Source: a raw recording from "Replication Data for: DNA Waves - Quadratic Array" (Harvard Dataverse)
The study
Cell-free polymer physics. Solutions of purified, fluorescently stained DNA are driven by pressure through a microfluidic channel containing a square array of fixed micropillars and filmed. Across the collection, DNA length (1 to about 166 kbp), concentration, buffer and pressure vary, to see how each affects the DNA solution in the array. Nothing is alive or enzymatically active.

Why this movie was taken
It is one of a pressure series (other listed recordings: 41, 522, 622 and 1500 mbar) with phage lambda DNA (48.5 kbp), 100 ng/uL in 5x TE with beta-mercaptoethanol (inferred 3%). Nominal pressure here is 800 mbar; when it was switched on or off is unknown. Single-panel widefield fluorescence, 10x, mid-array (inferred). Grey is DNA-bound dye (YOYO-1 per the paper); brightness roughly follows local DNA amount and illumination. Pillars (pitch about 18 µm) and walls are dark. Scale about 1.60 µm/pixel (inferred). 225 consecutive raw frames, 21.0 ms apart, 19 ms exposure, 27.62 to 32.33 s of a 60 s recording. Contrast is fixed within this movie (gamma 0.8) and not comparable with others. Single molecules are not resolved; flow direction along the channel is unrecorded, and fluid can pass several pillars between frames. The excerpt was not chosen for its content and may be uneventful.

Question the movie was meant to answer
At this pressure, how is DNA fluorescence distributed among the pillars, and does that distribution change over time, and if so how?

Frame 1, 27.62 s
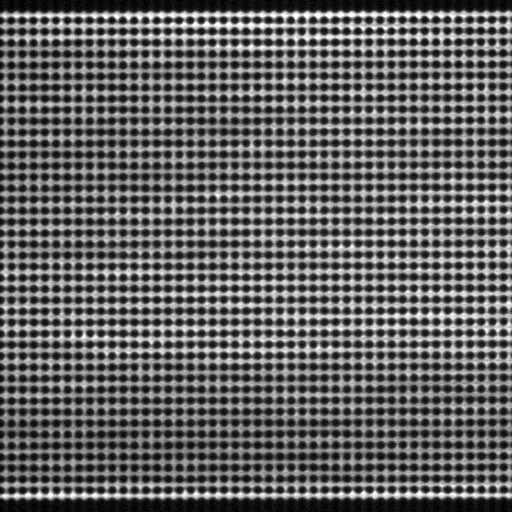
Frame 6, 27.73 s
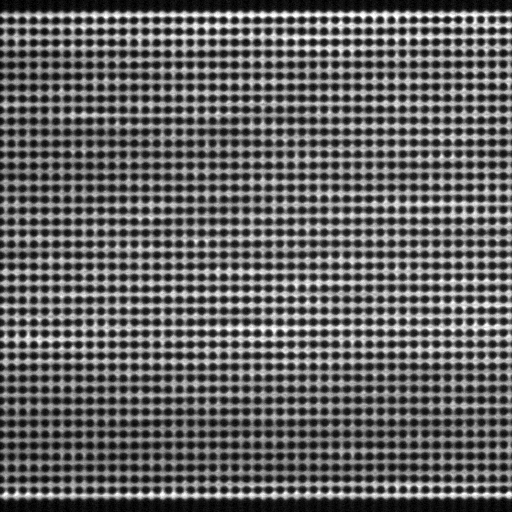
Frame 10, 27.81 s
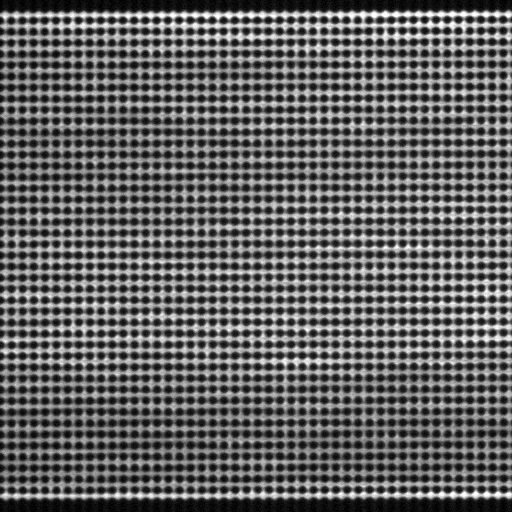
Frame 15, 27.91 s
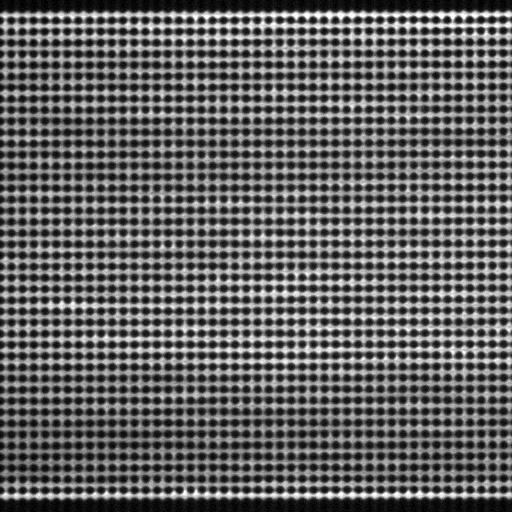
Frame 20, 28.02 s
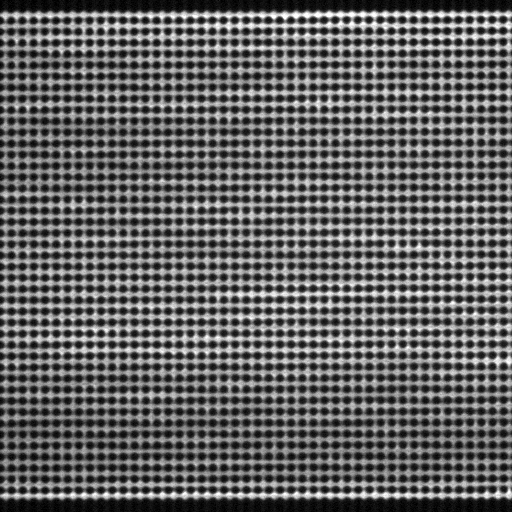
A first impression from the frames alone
Sustained antiphase side-to-side oscillation of the DNA-poor lines in the gaps. Seen: the DNA-poor lines in the gaps swing about 3 µm from side to side with a period near 0.4 s, neighbouring rows mostly move oppositely, and the amplitude does not visibly grow over 4.7 s (kymograph; about half a swing between frames 1 and 10 and again between 215 and 225). Lane fluid refills the view many times meanwhile, so uneven supply alone is a poor explanation. Established: Reynolds number around 0.1 or less makes inertia unlikely, and switching of DNA-poor gap regions is known from other square arrays at higher DNA concentration (PMC10893274). Inference: a saturated elastic instability with the lanes as coupling elements, present near the overlap concentration and without any large-scale bands. The general class of phenomenon is known; the regular, row-alternating form at this concentration is what merits attention.

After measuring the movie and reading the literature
DNA-poor gaps swing as a staggered wave
When a DNA solution is pushed quickly past a grid of tiny posts, the DNA-poor pockets between posts swing from side to side about 2.5 times a second, neighbouring rows swing in opposite directions, and the swings form a wave whose crests seem to move against the flow while bursts of swinging move with it.

Two tests needed for the mechanism could not be run: a weakly elastic solution at matched speed, and imaging that resolves flow inside the gaps. The source paper could not be opened either. What follows separates what is seen from what is inferred.

Seen. The DNA-poor line between successive pillars swings throughout the field: 1,763 gaps tracked over 225 frames, median 10-90% swing 2.6 um, peak 2.5 Hz. Neighbouring rows move oppositely in 40 of 40 row pairs, correlation -0.55 against a null of -0.01 +/- 0.03. Amplitude is steady. The oscillation is noisy, with autocorrelation 0.23 after one period, and row order fades within two or three rows.

Pillars move only 0.02 px. Blur from lane brightness contributes, sharing about 31% of the positional variance, but the row correlation is still -0.44 after lane signals are regressed out. The raw data were consecutive unaveraged frames; projection through the channel depth and the 19 ms exposure blur detail but cannot make rows alternate. The excerpt covers 4.7 s of one recording.

Along the channel the swings form a wave 12-13 pillars long. Phase steps leftward in 41 of 41 rows, lane texture moves rightward in 40 of 40 lanes at about 7.7 mm/s, and packets of swinging drift rightward in 8 of 8 row blocks at about 60 pillars/s. Phase therefore appears to run upstream while packets run downstream. One sample per pillar leaves the phase direction defined only modulo a cycle.

Other pressures, one movie each: antiphase in 40 of 40 row pairs at 622 mbar, 25 of 40 at 522, 26 of 40 at 1500, and 0 of 40 at 41. At 1500 the swing is strong but order is uneven and the packet direction inconsistent. Frequency rises roughly with pressure, although the 522 and 1500 peaks are poorly defined.

Inferred. The best explanation is alternate filling and emptying of an elastic vortex pair in each gap, coupled to lateral neighbours through shared lanes; halves facing one lane fill together (r = 0.44 after correction). Elasticity, vortices and coupling route are untested here.

Nearest known work, PMC10893274, from the same group, already reports DNA-poor gaps, paired vortices with cyclic shedding and side switching in square arrays at four times the concentration, and says the source paper showed local switching. What remains as possibly new is the row-antiphase order, its wavelength, and the opposed phase and packet directions. This is a new case of a known kind. A short-DNA control, a 40x recording and the source paper's supplement would settle mechanism and novelty.

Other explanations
1. Stage, camera or pump vibration: about 1%. The lattice moves 0.02 px and rows move oppositely.
2. Blur from lane brightness as the whole effect: about 3%. At most about a quarter of the displacement; row correlation survives regression at -0.44. As a partial contributor it is real (about 31% of positional variance is shared with lane signals).
3. Uneven DNA supply carried past in lanes: about 5%. Lane texture moves about 430 pillars/s, swing packets about 60 pillars/s, phase the other way.
4. Temporal aliasing at 47.6 Hz: about 2%. The 19 ms exposure would nearly erase a 45 Hz swing, and frequency rises with pressure.
5. A small-scale form or precursor of the published large DNA waves: about 45%, compatible with the best explanation. Published spectral wavelengths are about 300 um along and 150 um across at C/C* about 4; here about 220-230 um along and two rows (36 um) across.
6. Upstream phase as a sampling ambiguity (a downstream signal lagging about 0.93 cycle per pillar): cannot be excluded. This affects only the direction of phase, not the antiphase or the packet drift.

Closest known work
Nearest opened: PMC10893274 (passages read). Same: square array of similar pillars, lambda DNA, DNA-poor regions in gaps along the flow, two vortices per gap with cyclic accumulation and shedding, left-right switching, lateral coupling in dense ordered arrays, frequency rising with flow, shedding cascades downstream (sparse array). Differs: 400 ug/mL (C/C* about 4); passages read describe synchronised orientation in large waves, not row-by-row antiphase, upstream phase or downstream packets. What is left as new: the antiphase-row pattern with its 12-13 pillar wavelength and the phase/packet directions, at 100 ng/uL (C/C* about 1 by scaling, inference).
PMC10603618 (passages read): triangular pillars, asymmetric vortex pairs, about 1 Hz peak at a pillar, waves above a flow threshold; no antiphase rows in passages read.
PMC9611613 (passages read): pulsing and waves in DLD arrays above C*; no gap-level phase.
PMC6368571 (search abstract only): elastic waves between two obstacles, not an array.
PMC6203773 (search abstract only): alternating vortex lattice of swimming bacteria among pillars; similar order, different mechanism.
Qin et al. 2019 (upstream elastic wave at a confined cylinder): known only as cited in PMC10893274, not opened.

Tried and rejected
Rejected as whole explanations: vibration, lane-brightness blur, chance antiphase. Corrected: 'clearest at the lower fade' and 'regular'.
Measurements against or weakening my reading: lane signals share about 31% of the positional variance and lower the row correlation from -0.55 to -0.44; row order lasts only 2-3 rows; the 522 mbar peak differs between movie halves, 2.0 and 1.3 Hz; at 1500 mbar the row correlation is only -0.09, with one sub-region +0.07, the f peak is poorly defined, and the two halves of the gap no longer anticorrelate once lanes are regressed out (-0.02); packet drift is inconsistent in 2 of 8 blocks at 622 and 1 of 8 at 522, with no consistent direction at 1500. Packet ridge at short lags stays at zero because of fixed-gap persistence; only lags of 12 frames or more are informative. Early lane speeds were quantised by the pillar pitch; the 1500 mbar speed in a check hits the search limit and is not used. The 0.6 Hz 41 mbar 'peak' is a search-edge value. A local bright stationary feature near row 20, column 31 disturbs the 1500 mbar movie.

